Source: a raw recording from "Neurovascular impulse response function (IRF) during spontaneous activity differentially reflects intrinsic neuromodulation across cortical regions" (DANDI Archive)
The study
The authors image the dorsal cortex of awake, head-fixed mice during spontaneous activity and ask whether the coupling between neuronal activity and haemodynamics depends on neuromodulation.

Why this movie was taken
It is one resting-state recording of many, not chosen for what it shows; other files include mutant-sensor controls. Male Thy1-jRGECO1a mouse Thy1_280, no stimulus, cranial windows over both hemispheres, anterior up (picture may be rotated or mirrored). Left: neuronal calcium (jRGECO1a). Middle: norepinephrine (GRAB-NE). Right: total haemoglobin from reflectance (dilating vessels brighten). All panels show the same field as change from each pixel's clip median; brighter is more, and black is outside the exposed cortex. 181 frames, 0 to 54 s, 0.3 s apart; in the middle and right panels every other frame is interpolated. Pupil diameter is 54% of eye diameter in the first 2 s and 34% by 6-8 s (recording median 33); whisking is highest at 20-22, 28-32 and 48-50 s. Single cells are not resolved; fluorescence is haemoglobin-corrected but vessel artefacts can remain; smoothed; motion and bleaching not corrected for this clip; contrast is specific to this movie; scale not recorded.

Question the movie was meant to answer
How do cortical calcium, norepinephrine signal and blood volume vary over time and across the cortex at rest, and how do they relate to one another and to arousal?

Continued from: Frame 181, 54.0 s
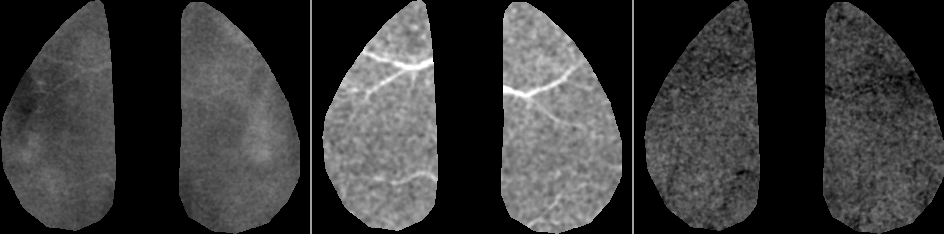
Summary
Pyramidal cells set where the cortex receives more blood, while slower and faster cortex-wide influences raise or lower it everywhere. Blood volume began high with a wide pupil and raised central calcium (0 s) and reached its median by about 2 s. Calcium then alternated between regional bursts, often near-mirrored, and deep silence, probably down states. Posterior bursts (4.2-4.8, 24.3-25.8, 44.1 s) were matched by blood volume rises in the same place, but mainly in one hemisphere. In three whisking episodes (about 20, 28-32 and 48-50 s), central and medial cortex activated bilaterally and central vessels filled about 1 s later. GRAB-NE signal averaged 0.6 to 0.8% above its median late in or after each (21-24, 30-36.6, 50.4-52.2 s), while blood volume fell and central cortex kept its blood longest. Abrupt whole-cortex blood volume swings (11.4, 42.0, 54.0 s) took about 0.6 s, too fast for convincing adrenergic constriction; breathing, pulse, motion or noise may contribute.

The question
Partly. Calcium is regional and fast, blood volume is both regional and global, and the norepinephrine signal is broad. Central blood volume follows central calcium closely, best at about 0.6 s across the clip (r about 0.8) and 1-1.5 s after posterior bursts. Norepinephrine opposes blood volume after whisking (22.2-24, 33.6-36.6, 51.6 s), but both are low at 13-19 and 43-44 s; overall the opposition is weak (r about -0.3 with blood volume 1.8 s later, within chance for one clip). Tissue haemoglobin absorption probably explains little of it, since a local surplus of 2 uM dimmed GRAB-NE by only about 0.2%. The larger doubt is specificity: in two clips from one mutant-sensor mouse, fluorescence also rose within about 2 s of whisking, with slow excursions as large, though there it tended to rise with blood volume. In other work, widefield GRAB-NE1m responses resembled those of plain GFP [PMC12119086]. In another clip from this mouse, GRAB-NE and blood volume rose together as the pupil dilated. Single GRAB-NE steps are too noisy to read, and one animal without manipulation cannot show causation.

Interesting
First, posterior firing was less lopsided than its blood supply. At 4.8 s both posterior cortices reached similar calcium peaks, one starting earlier and lasting longer, yet blood volume rose about 2.3 against 0.5 uM. Duration, local arteriolar anatomy or unequal depth of firing could explain this. Fairly sure of the pattern, unsure of the cause; map visual areas and drive each side with matched optogenetic pulses.

Second, brief lateral and frontolateral bursts left only small local blood volume rises, averaging about 0.4 uM near 0.9 s, and some left none, whereas longer posterior and central activity gave 1 to 2 uM. Arterioles may integrate activity; elsewhere, dilation progresses as stimulation is sustained [PMC9780254]. Moderately sure; vary pulse duration, with and without adrenergic blockade.

Third, GRAB-NE was highest as whisking episodes ended, and stayed raised for several seconds after the second while blood volume was mostly low. Release outlasting movement, sensor kinetics or a non-specific fluorescence change could explain this. Low to moderate confidence; record locus coeruleus axon calcium beside active and mutant sensors, across many bouts.

